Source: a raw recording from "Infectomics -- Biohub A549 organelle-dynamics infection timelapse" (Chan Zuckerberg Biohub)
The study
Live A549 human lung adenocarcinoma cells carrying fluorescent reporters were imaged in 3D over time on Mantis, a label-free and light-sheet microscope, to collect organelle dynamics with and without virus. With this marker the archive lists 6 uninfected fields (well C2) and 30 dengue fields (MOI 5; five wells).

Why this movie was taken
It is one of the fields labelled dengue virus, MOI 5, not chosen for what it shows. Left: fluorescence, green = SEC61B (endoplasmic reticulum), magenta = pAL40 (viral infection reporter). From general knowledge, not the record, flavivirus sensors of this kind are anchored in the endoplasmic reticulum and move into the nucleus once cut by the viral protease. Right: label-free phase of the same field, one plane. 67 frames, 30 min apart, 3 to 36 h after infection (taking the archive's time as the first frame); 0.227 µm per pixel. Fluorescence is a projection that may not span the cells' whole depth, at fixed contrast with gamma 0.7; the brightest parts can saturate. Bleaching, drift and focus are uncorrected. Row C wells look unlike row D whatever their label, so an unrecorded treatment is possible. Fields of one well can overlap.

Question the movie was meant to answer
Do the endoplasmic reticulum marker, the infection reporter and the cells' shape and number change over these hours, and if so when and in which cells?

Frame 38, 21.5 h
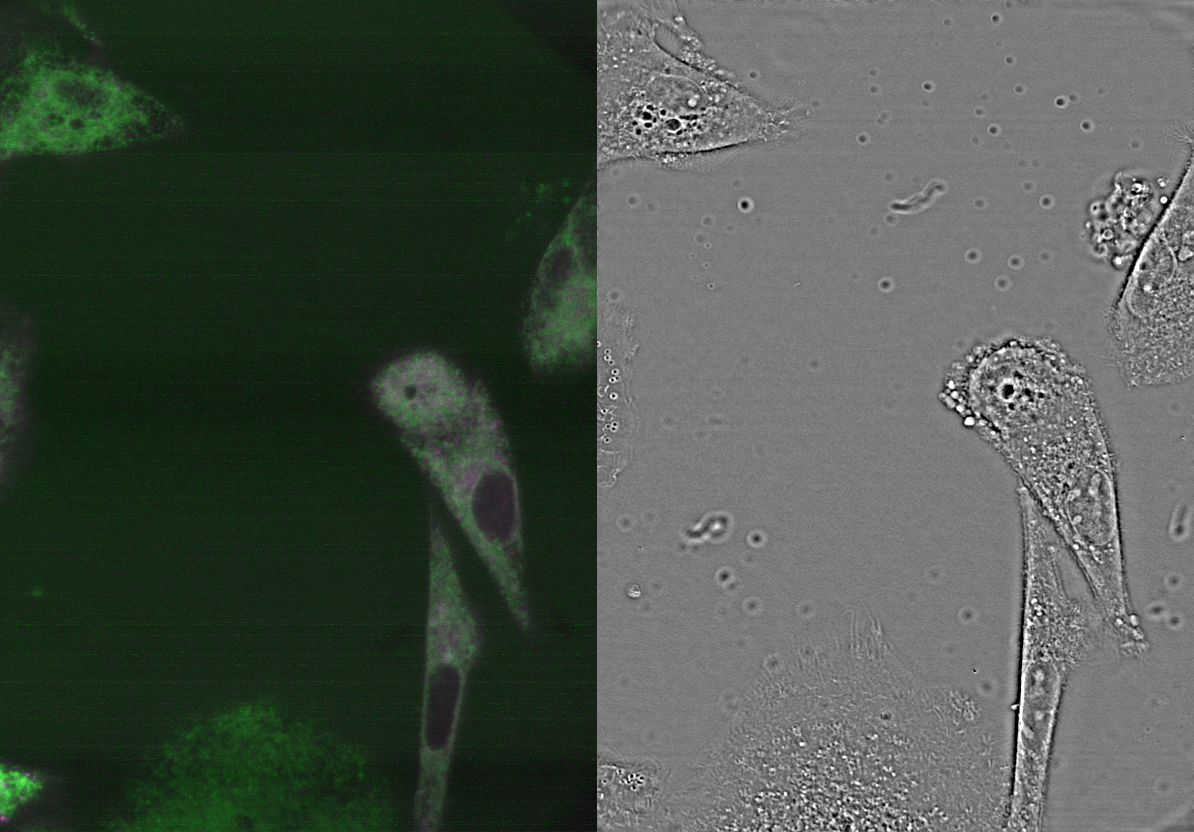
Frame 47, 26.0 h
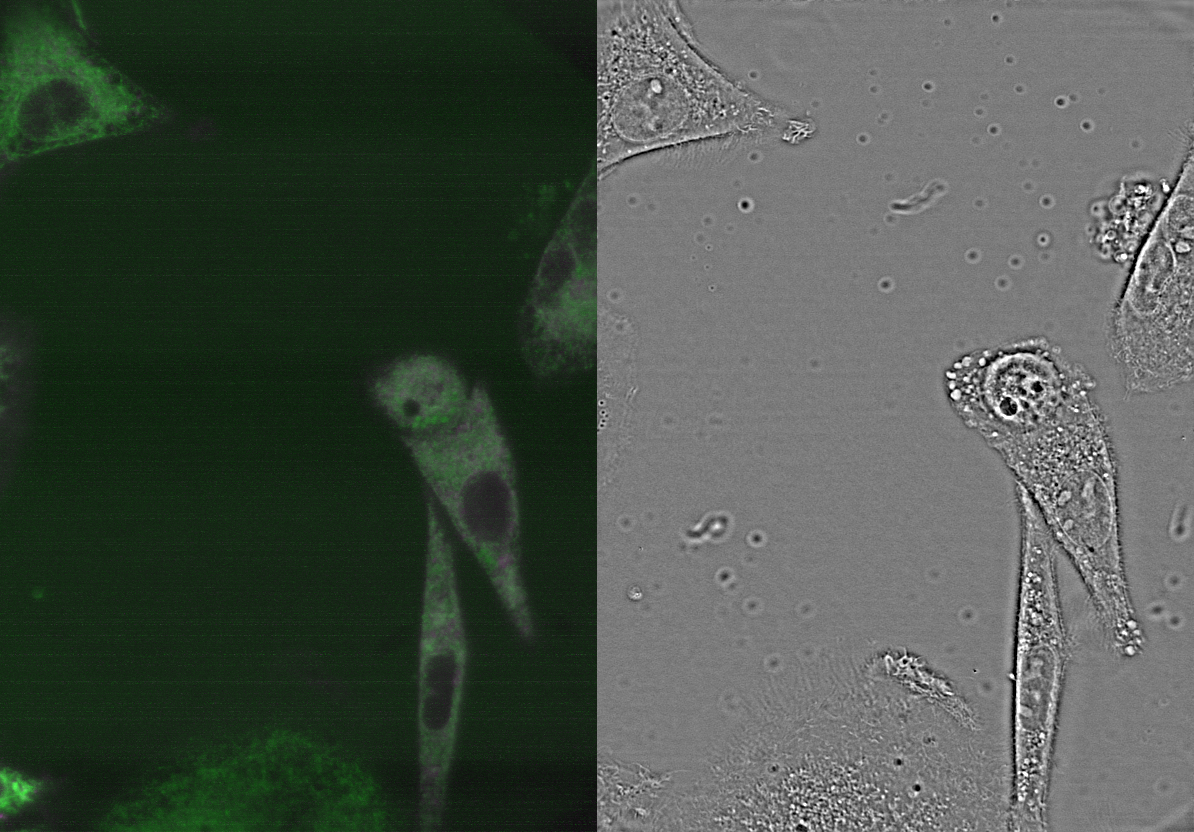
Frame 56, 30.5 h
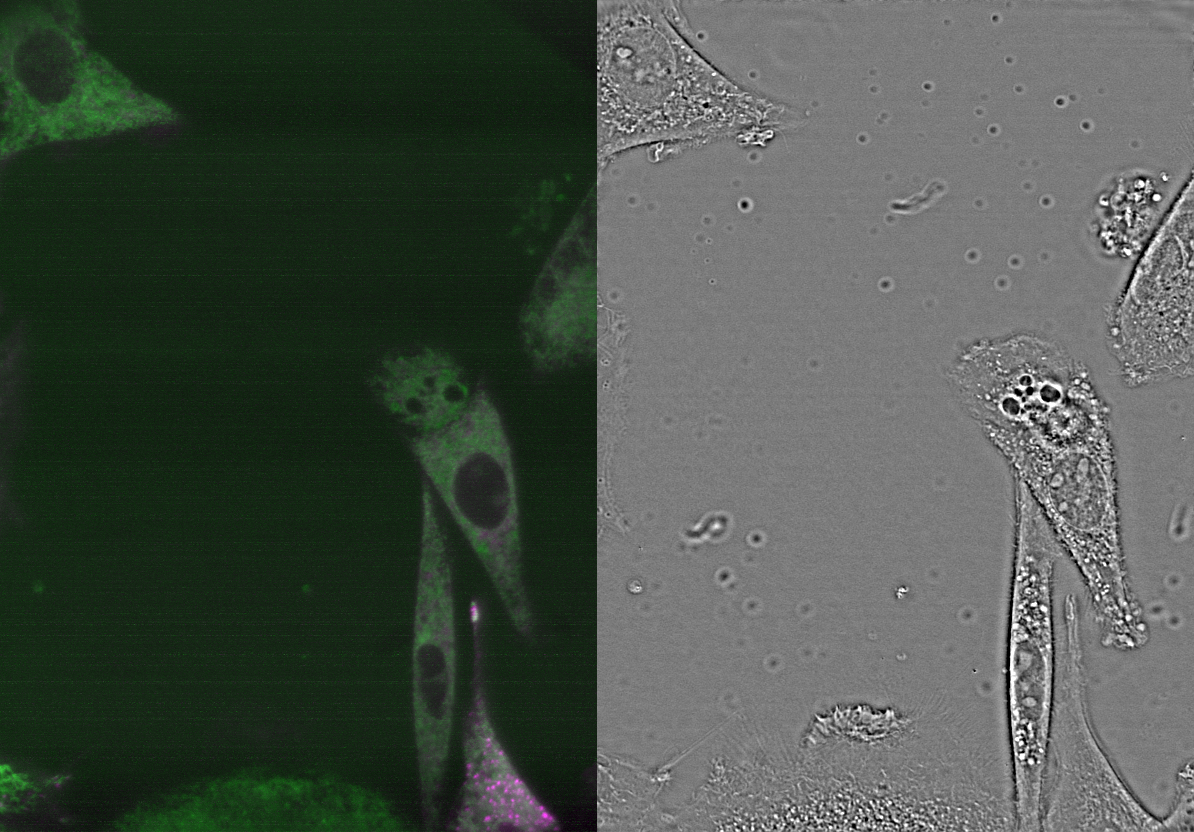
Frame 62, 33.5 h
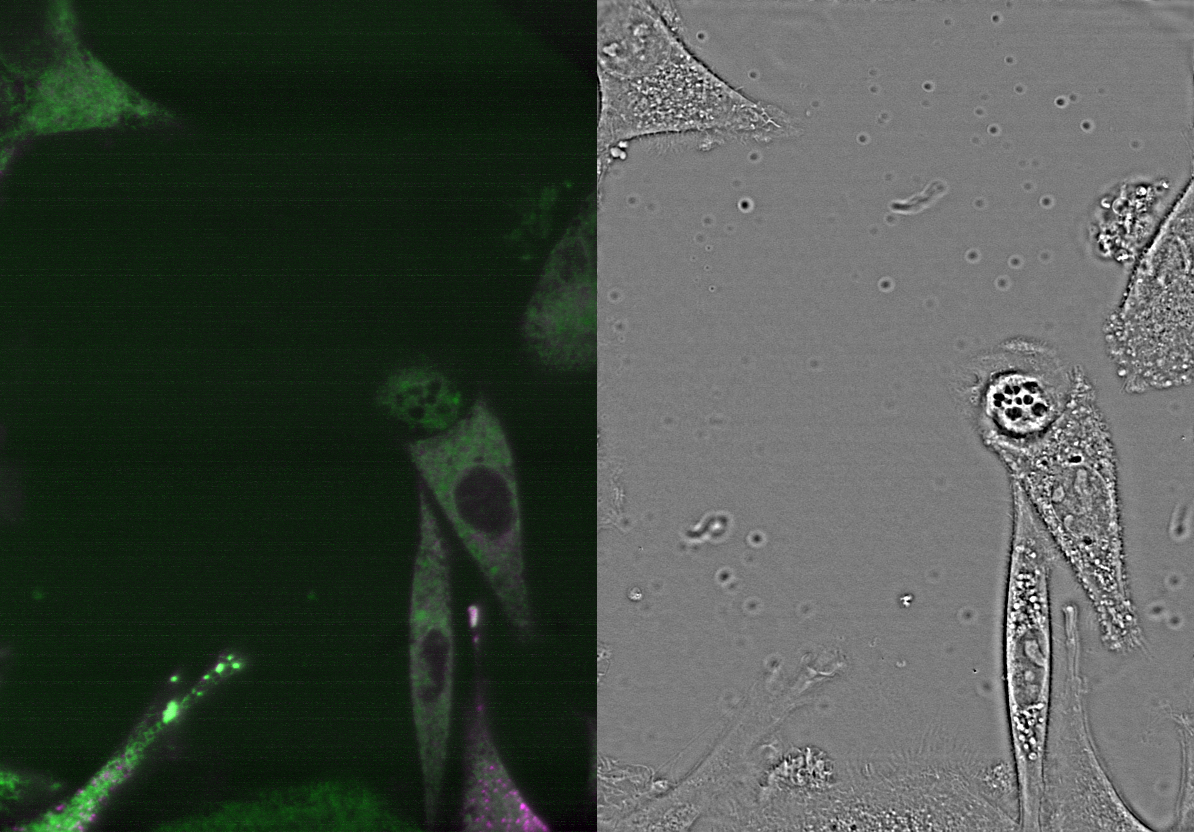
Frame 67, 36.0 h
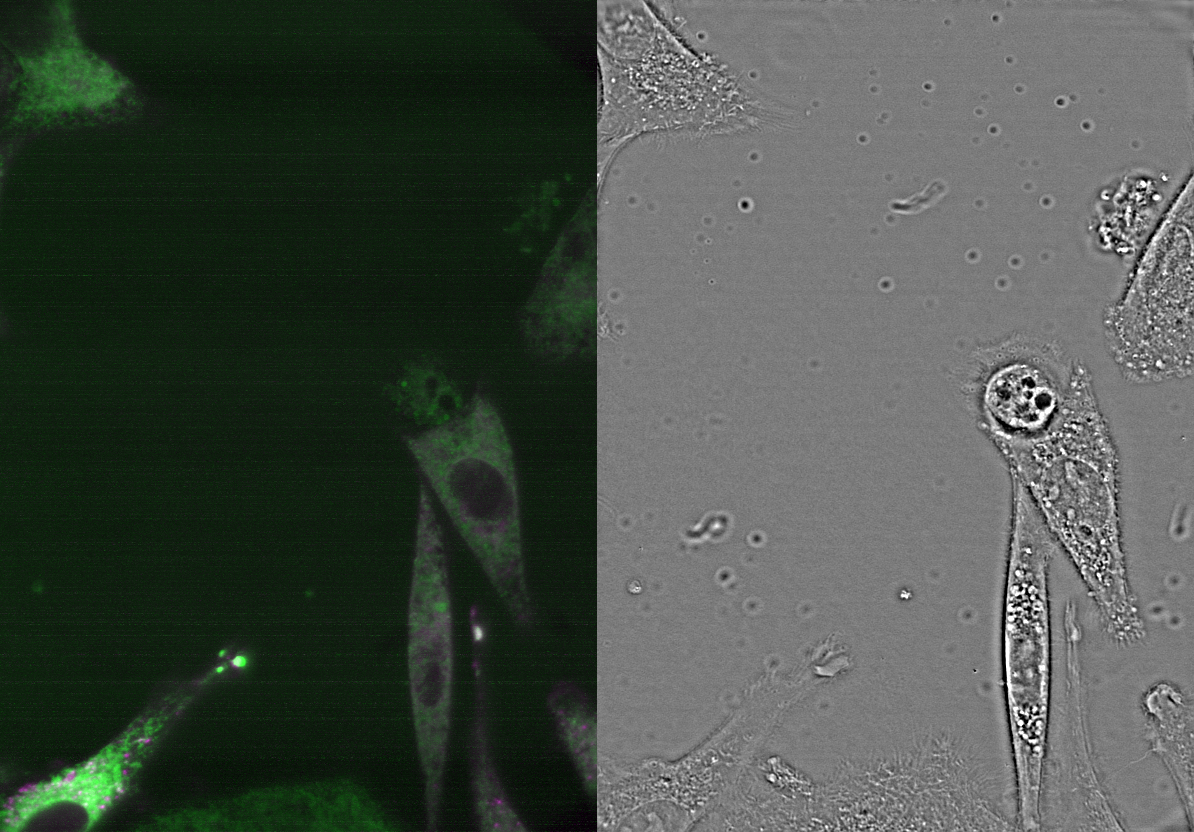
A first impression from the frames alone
One cell loses the viral sensor much faster than SEC61B, hours before it compacts, while its contact neighbour does not. Seen: the notes' measurements put this cell's sensor-to-SEC61B ratio near 1 until about 22.5 h, half of that at 30.5 h and below half at 36 h, while the lower cell stays near 0.9. The close-ups agree, with the upper cell becoming almost SEC61B-only from about 26 h. Established: bleaching under shared illumination should affect touching cells similarly. Inference: the cell selectively degrades, stops making or leaks the sensor. Because the loss begins about 9 h before the dome forms at 32 h, it could be an early marker of decline. A soluble sensor fraction escaping a leaky membrane would leave membrane-anchored SEC61B behind; translational shutoff would also do so if the sensor turns over faster.

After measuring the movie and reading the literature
Sensor fades faster in one vacuolating cell
In 1 cell that fills with vacuoles and balls up, the red infection-sensor glow falls faster than the green endoplasmic reticulum glow and faster than in the cell touching it, but vacuoles were growing before the split, and 3 cleanly followed cells elsewhere, 2 of them in a well labelled uninfected, show a slower version without dying, so it is not shown to be a warning of death.

No cause can be tested here: there is no z-stack, unilluminated control or synthesis block, and the event is one cell.

What is seen is real. With gamma undone, background removed and vacuoles masked, the upper cell's sensor-to-SEC61B ratio drops from 0.92 at 22.5 h to 0.32 at 36 h. Over 22-32 h the sensor falls about twice as fast as SEC61B, which also falls (-0.150 and -0.075 per h). Equal blurring and other disc sizes keep the fall.

The first reading needs narrowing. The neighbour also declines, to 0.62 on ER pixels, though only to 0.78-0.85 in unmasked discs that take in red haze over its nucleus. Before about 27 h it declined no slower than the upper cell; the upper cell then breaks away (26.8 h in larger discs, 24-26 h in smaller), roughly 4.5-6.5 h before the dome at 31.5-33.5 h. Holes in its ER had already grown from under 1 µm² at 16 h to about 10 µm² by 26 h, so the ratio is not the first sign of trouble.

Other fields argue against a specific death marker. Of 42 tracked segments, 7 fall at -0.04 per h or steeper; 3 are clean, one in C3 and two in a well labelled uninfected, none dead by 36 h. The one cell followed to bursting kept its ratio at 0.46-0.55. None of the 42 matches the upper cell (-0.097 per h), though it was measured by a different method.

The simplest account, inferred at about 50%, is a sensor replaced more slowly than it is lost, through turnover, light or both, in a failing cell. Against it, both colours fell equally at 6-22 h, 16 of 42 segments rise in ratio, and two late entrants became more sensor-rich while resident. Active clearance remains possible; leakage is unlikely.

The projection could contribute: the red channel is hazier and this cell changes height. Two rounded C3 cells keep most of their ratio (0.71-0.92 and 0.95-1.00), and ER-minus-vacuole contrast still falls, but a colour-dependent depth offset is not excluded.

Infection is not demonstrated. The sensor was not seen in this nucleus while it was visible, to about 14 h; later it is hidden, whereas D3 nuclei become bright. Row C may carry an unrecorded treatment.

The record reports no result. The nearest paper opened is a dual dengue/ER reporter (PMC9640912); turnover imaging (PMC4043113) and vacuolating Zika-infected muscle cells (PMC7508361) supply the known principles. Only this single-cell description is left as new.

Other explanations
1. Active selective degradation of the sensor, about 20%. For: steepest fall measured; red puncta fade. Against: puncta fade in neighbours too; no new compartment seen. Untested.
2. Leak of a soluble sensor fraction, about 5%. Against: loss is gradual over 9 h and the remaining sensor keeps an ER pattern; 1 of 1 cells followed to bursting (C3 #111) held 0.46-0.55 until 34.5 h.
3. Height, projection or haze, about 15% as main cause. For: the red channel is hazier, the cell changes height as it diverges, and a channel-dependent axial offset cannot be tested here. Against: 2 rounded C3 cells keep most of their ratio (#4 0.71-0.92, with dips; #107 0.95 to 1.00, 25.5-32.5 h); equal blurring changes nothing; ER-minus-vacuole contrast falls unevenly from 0.63 (26 h) to 0.39, 0.45, 0.38 (30.5 h) and 0.19 (36 h), but that was not measured in the neighbour.
4. Background, gamma, saturation, drift, under 5%.
5. Infection-specific early marker of decline, about 5%. Against: vacuoles come first; 2 clean cells in the uninfected well show a slower fall; 1 of 1 bursting cells lacks it.

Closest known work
Nearest opened: PMC9640912 (passages), dual reporter for dengue protease plus ER in live cells. Same: two-colour ER/sensor imaging and a per-cell reporter-to-ER ratio. Differs: ratio taken in the nucleus to score cleavage; the passages read describe no loss of sensor from the ER. Left as new: only the description of 1 cell whose ER sensor ratio falls as it vacuolates.
PMC4043113 (passages): protein turnover read by timers and photoswitching, with bleaching as a limit; no infection or death.
PMC7508361 (passages): Zika-infected muscle cells, vacuolation, paraptosis-like death, reduced protein synthesis; other virus and cells, no two-reporter ratio.
Abstracts only: PMC6070287, single-cell translation shutoff in herpes spread; PMC6548237 and PMC4725204, two-colour ratios report protein age.

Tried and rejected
A watershed segmentation merged the touching cells around frames 38-44 and was dropped for discs with ER masks. Automatic tracking also failed to follow the upper cell separately after about 17.5 h. Pixel-slope ratios, noisy, show a weaker split: upper 0.39 to 0.15, lower 0.62 to 0.34 at 22.5-36 h, i.e. to 38% against 55%. A phase-texture measure of doming was uninformative. 15 px discs gave unstable neighbour values (0.80-1.33).

